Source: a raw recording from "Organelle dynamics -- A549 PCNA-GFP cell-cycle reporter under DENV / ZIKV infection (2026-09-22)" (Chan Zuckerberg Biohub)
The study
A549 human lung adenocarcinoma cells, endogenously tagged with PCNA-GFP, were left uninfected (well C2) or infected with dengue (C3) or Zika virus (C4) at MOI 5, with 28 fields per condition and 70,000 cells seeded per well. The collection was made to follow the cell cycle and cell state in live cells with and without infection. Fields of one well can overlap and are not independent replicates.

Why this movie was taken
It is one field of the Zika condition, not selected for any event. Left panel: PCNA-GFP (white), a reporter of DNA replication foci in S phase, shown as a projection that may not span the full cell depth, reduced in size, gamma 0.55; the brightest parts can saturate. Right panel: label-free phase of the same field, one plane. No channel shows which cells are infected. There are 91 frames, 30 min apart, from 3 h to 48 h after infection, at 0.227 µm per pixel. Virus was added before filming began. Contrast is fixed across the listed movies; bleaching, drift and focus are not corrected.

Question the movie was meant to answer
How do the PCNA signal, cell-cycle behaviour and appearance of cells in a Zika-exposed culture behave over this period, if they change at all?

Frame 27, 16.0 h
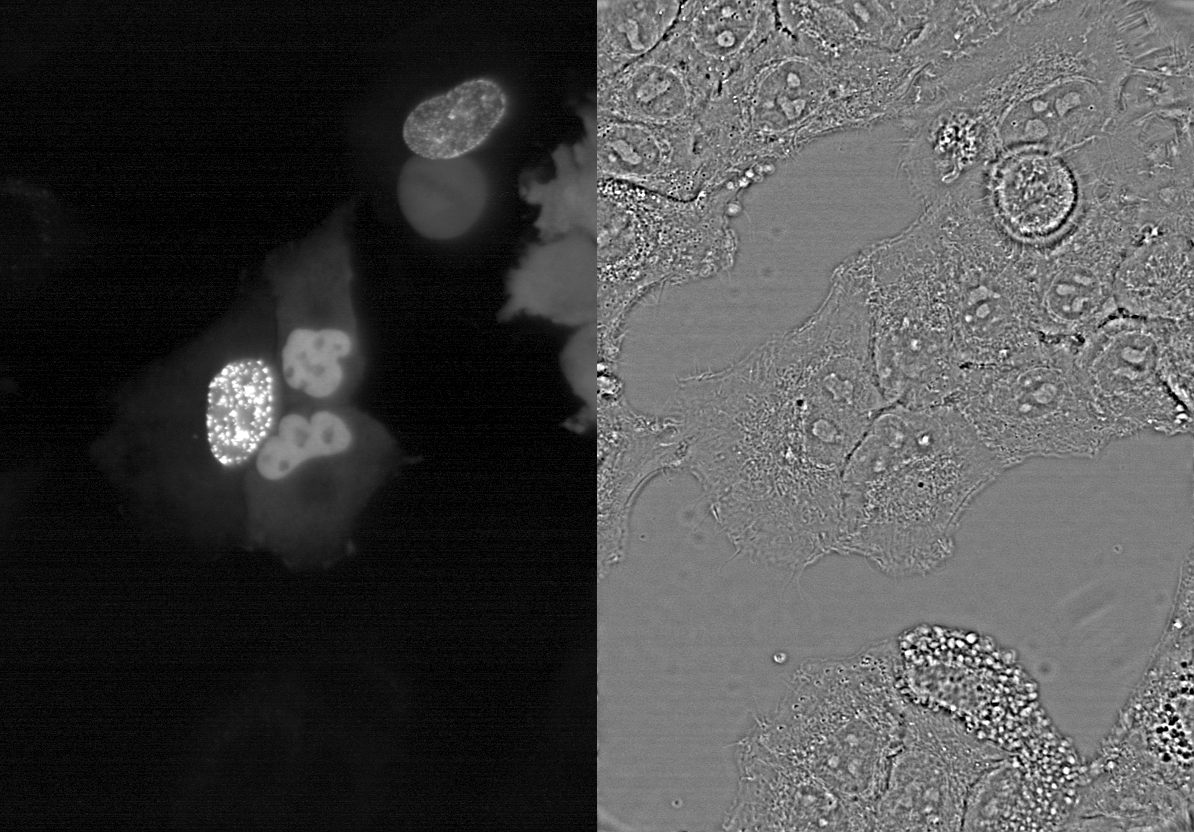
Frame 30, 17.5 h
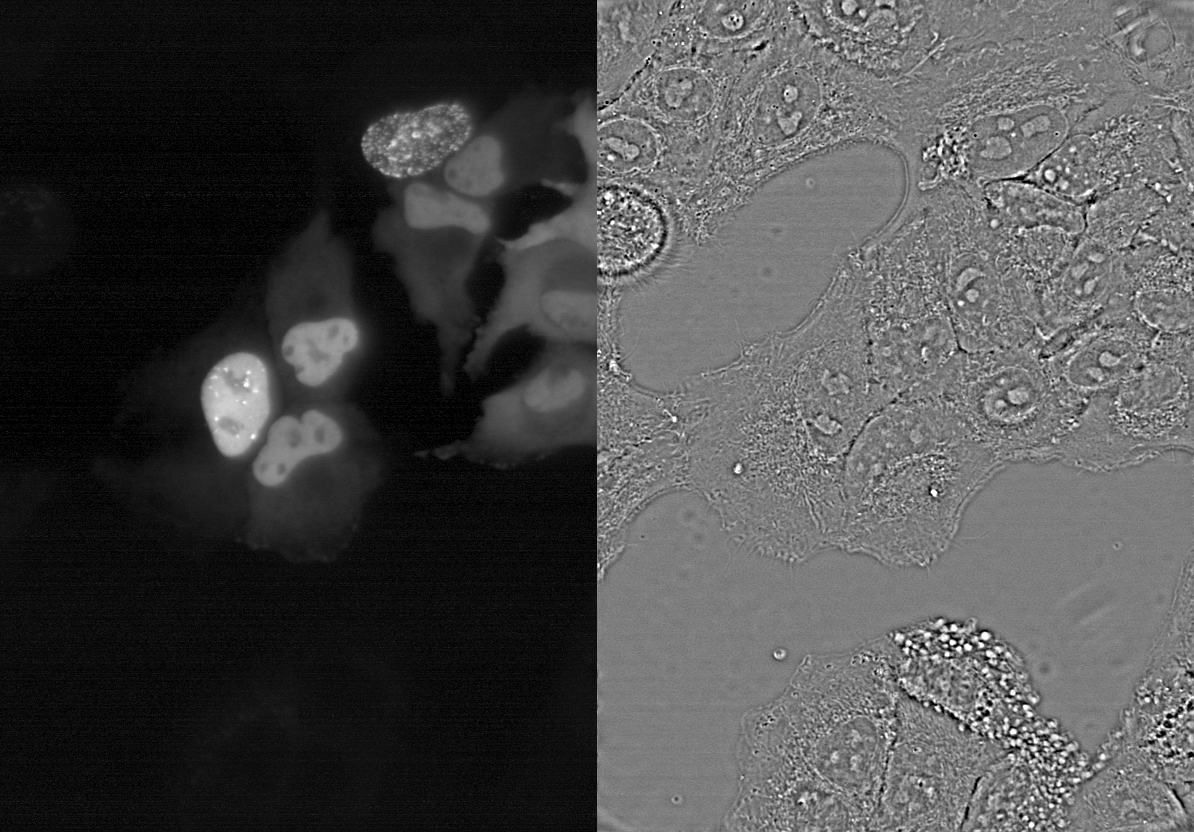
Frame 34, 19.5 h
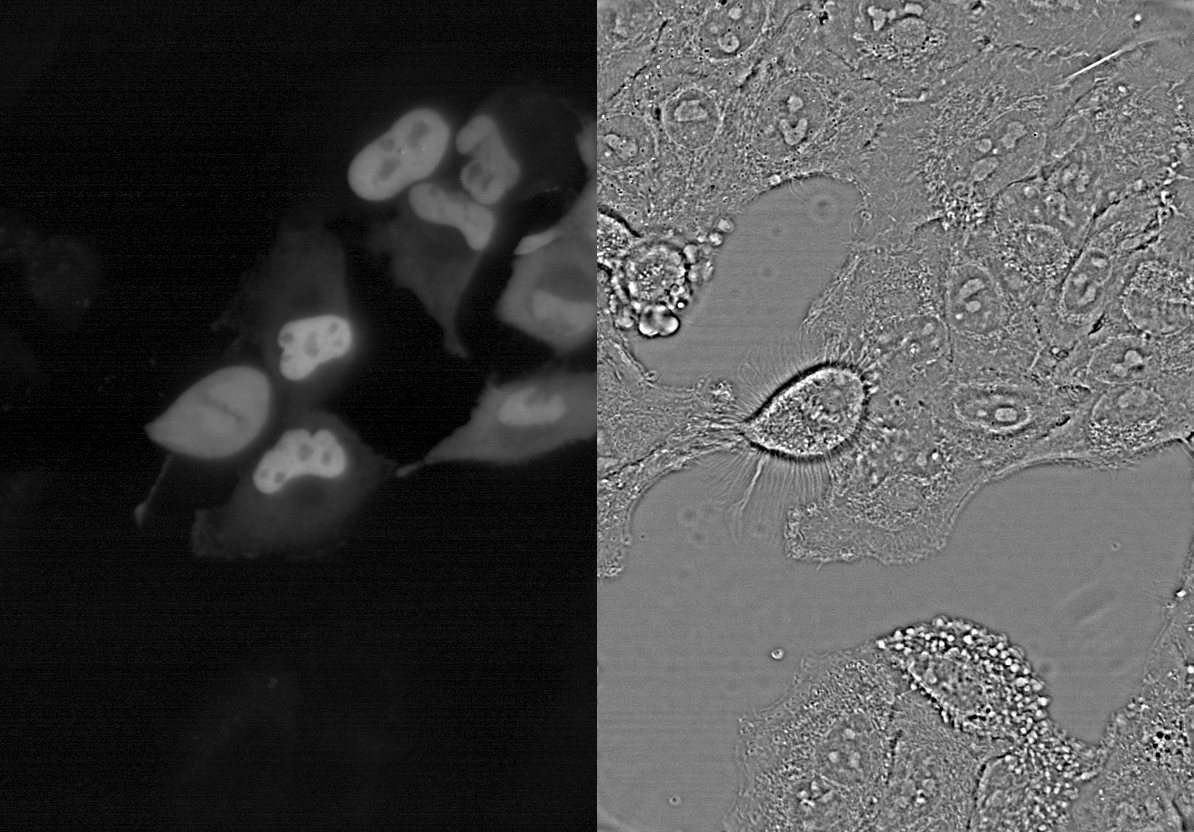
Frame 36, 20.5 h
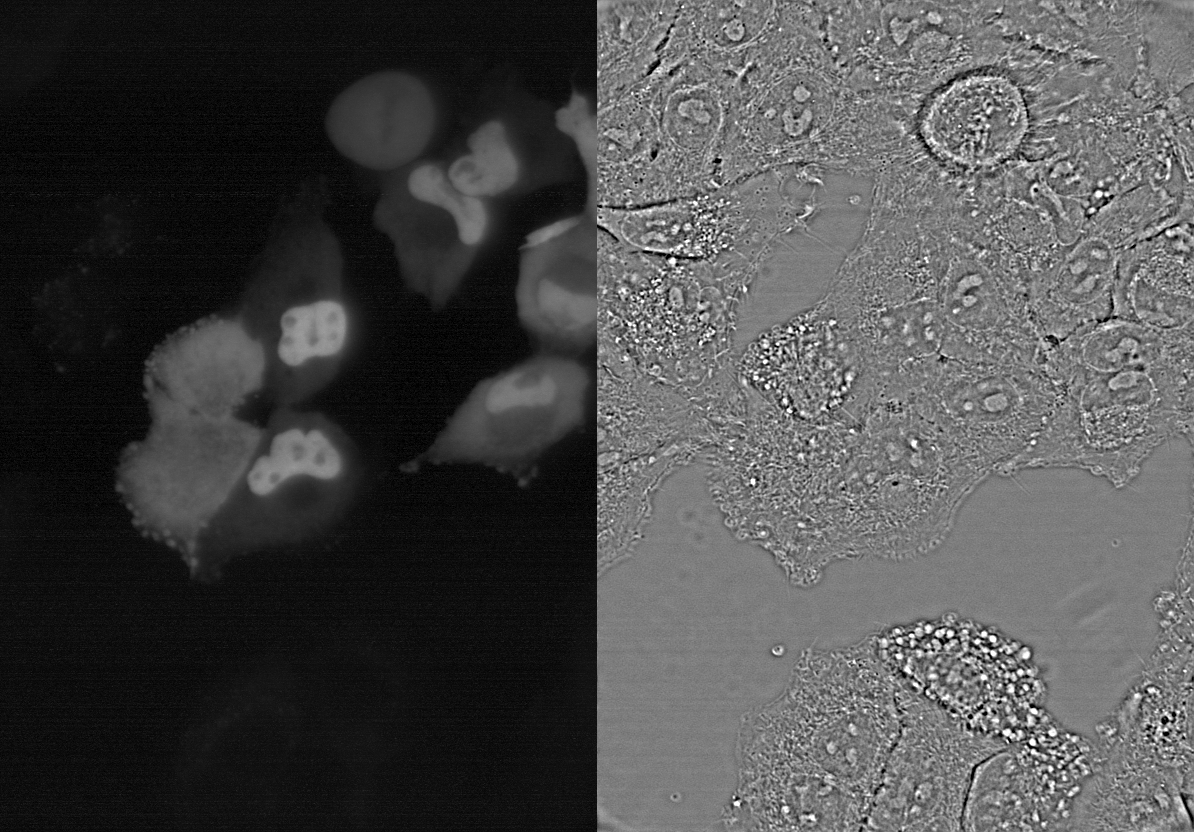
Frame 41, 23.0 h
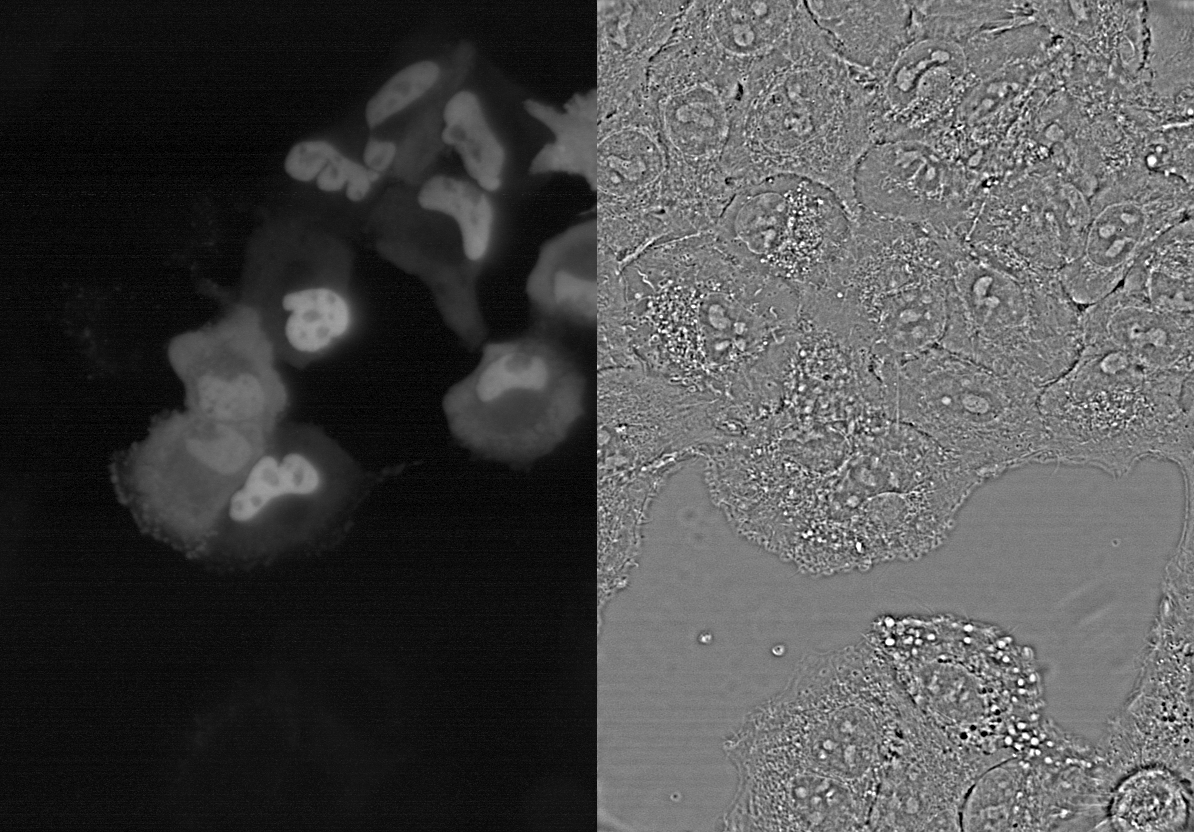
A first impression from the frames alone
Five deaths fall 11.5 to 16 h after the cell's own birth, with two sister pairs dying close together. Seen: daughters born at about 16 h collapse at 30 and 32 h. Daughters born at about 20.5 h collapse at 36 and 36.5 h. One daughter born at about 16.5 h collapses at 28 h while its sister lives on. Thus four deaths lie 14 to 16 h after division although they are spread over 6.5 h of infection time. The pair born at 10 h lives past 48 h. Inference: death may be timed from the last mitosis, or set by a state inherited from the mother, rather than by time since virus addition. Sister-correlated death is known in drug-treated cells; a division-linked clock in a Zika-exposed culture is the part to test. The sample is five cells, and the split pair counts against strict inheritance.

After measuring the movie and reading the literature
Death at a set age after division: not established
In one Zika-exposed field five cells died 12 to 16.5 hours after they were born by division, but over five fields only 6 of 17 such deaths fall between 14 and 16.5 hours and 22 of 38 daughters outlive 17 hours, so a fixed timer is not supported, although a loose effect of cell age is not excluded.

The tests came out against a tight division clock and inconclusive on a loose one. Infection and caspase state per cell cannot be tested here.

Seen: in this Zika-exposed A549 field a daughter born at 16.5 h fragments at 28.5 h, a pair born at 16 h collapses at 30 and 32 h, and a pair born at 20 h collapses at 36 and 36.5 h. For these five cells, ages at death vary less than times after infection.

The count widens once missed cells are added. A dim pair born at about 20 h beside the 36 h pair loses one daughter at 44 h, while the other lives to 48 h. A dim product of an aberrant division, with no visible nucleus, dies at 14 h of age and fits, but may be a fragment. Five of seven main-field deaths then lie at 14-16.5 h. In four other fields of the same well only one of ten does, with ages from 9 to 28.5 h. Over five fields it is 6 of 17 deaths, and 22 of 38 daughters pass 17 h alive. At least three cells died without dividing in the film.

Several measurements lean the other way. Age varies slightly less than infection time in each full set, with permutation P of 0.10-0.27. A censored fit favours age over infection time by 3.6 AIC units, in 78% of bootstraps, but the lead vanishes when one death at 15 h is removed, and is absent in the main field. The fitted hazard is broad. So a loose effect of age remains possible; a timer does not follow.

Sisters agree on living or dying in 10 of 16 pairs with known fates, against 7.9 expected (P = 0.28). When both die, gaps average 2.9 h in four pairs against 4.6 h in seven equal-age unrelated comparisons, too few to decide, and sisters often touch and share surroundings.

In one uninfected field 0 of 6 daughters was seen to die. That fits a viral cause but does not show it.

Inferred: births bunched at 16-21 h and deaths mostly at 28.5-44 h make such ages common, and three families in one field aligned. The contrast between fields (P = 0.035) was found after choosing the field.

The nearest paper opened reports death of progeny after division in Zika-infected neural progenitors; sister-correlated death is known in drug-treated cells. The record has no paper. Nothing is left as an established new result; the archive's lineage tracks could test a loose age effect.

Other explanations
1. Loose rise of death risk with age since mitosis, not a timer: about 20%. For: AIC lead of 3.6. Against: the lead rests on one early death; cells die without a filmed division; age and infection time rise together in every cell.
2. Fixed 14-16 h clock across this culture: about 2%. 6 of 17 deaths fit; 22 daughters pass 17 h.
3. Inherited state making sisters die together (overlaps with others): about 15%. For: gaps of 0.5, 2 and 2.5 h in 3 of 4 both-dead pairs. Against: fate agreement is no better than chance; touching sisters share surroundings.
4. Sharp infection-time clock: about 10%. Deaths span 15-44 h; without one death the other fields narrow to 34.5-43 h. Actual infection time per cell is unknown.
5. Death after aberrant division: possible for (e) only. Lobed daughters also occur and survive in the uninfected field.
6. Phototoxicity or reporter selection: not excluded; 0 of 6 daughters died in the one control field, too few to exclude it.
7. Scoring error: excluded for the five listed; identity loss is possible for some edge cells elsewhere.

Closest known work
Nearest: PMC5180086 (opened in excerpts). Zika in human neural progenitors, live imaging, abnormal mitoses and death of progeny after division, including in interphase. Same virus and same kind of event; different cell, and no alignment of death to birth in the passages read.
PMC6039982 (opened in excerpts): A549 tracked under yessotoxin; sisters tend to die by the same modality and sister sub-trees look correlated in size. Same cell line; toxin, not virus.
PMC6303304 (opened in excerpts): leukaemia cells under vincristine, sister times to death strongly correlated. Not viral.
PMC7271993 (opened in excerpts): TRAIL in NCI-H460; takes siblings dying after mitosis to die synchronously and shortly after it. Not viral.
PMC7349056 (opened in excerpts): Zika in A549, bulk; cites A549 apoptosis 48 h after high-MOI infection.
PMC11441705 (not opened): death linked to mitotic behaviour under chemotherapy.
Left as new: nothing established; only the untested possibility of an age effect on death in Zika-exposed A549.

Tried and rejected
Birth against infection alignment by SD, permutation, regression (slope 0.70, r 0.57; not proof, because death must follow birth) and censored Weibull fits: inconclusive. Removing the possible fragment (e) leaves the AIC lead at 3.7; removing the 15 h death gives a tie. Permutation for all fields used the 4,243 of 20,000 shuffles with birth before death. Tests treat daughters as independent except where pairs were shuffled or bootstrapped.
Projection, averaging, excerpting: the projection may not span the cell depth, so it could hide a nucleus in (e) or merge overlapping cells. It is unlikely to create the five listed collapses, which are also seen in phase for those checked. Choosing one field, and cells entering or leaving the frame, could have produced the tight cluster.
Excluded: edge cells with unknown births, the overlapping bright cluster in 0087 (births about 18.5 h, later bodies not separable), a top-left cell in 0073 dying at 39 h, and bodies entering the bottom of the main field. PCNA-dark cells were not counted systematically. One unblinded observer, no ultrack lineages, one Zika well.

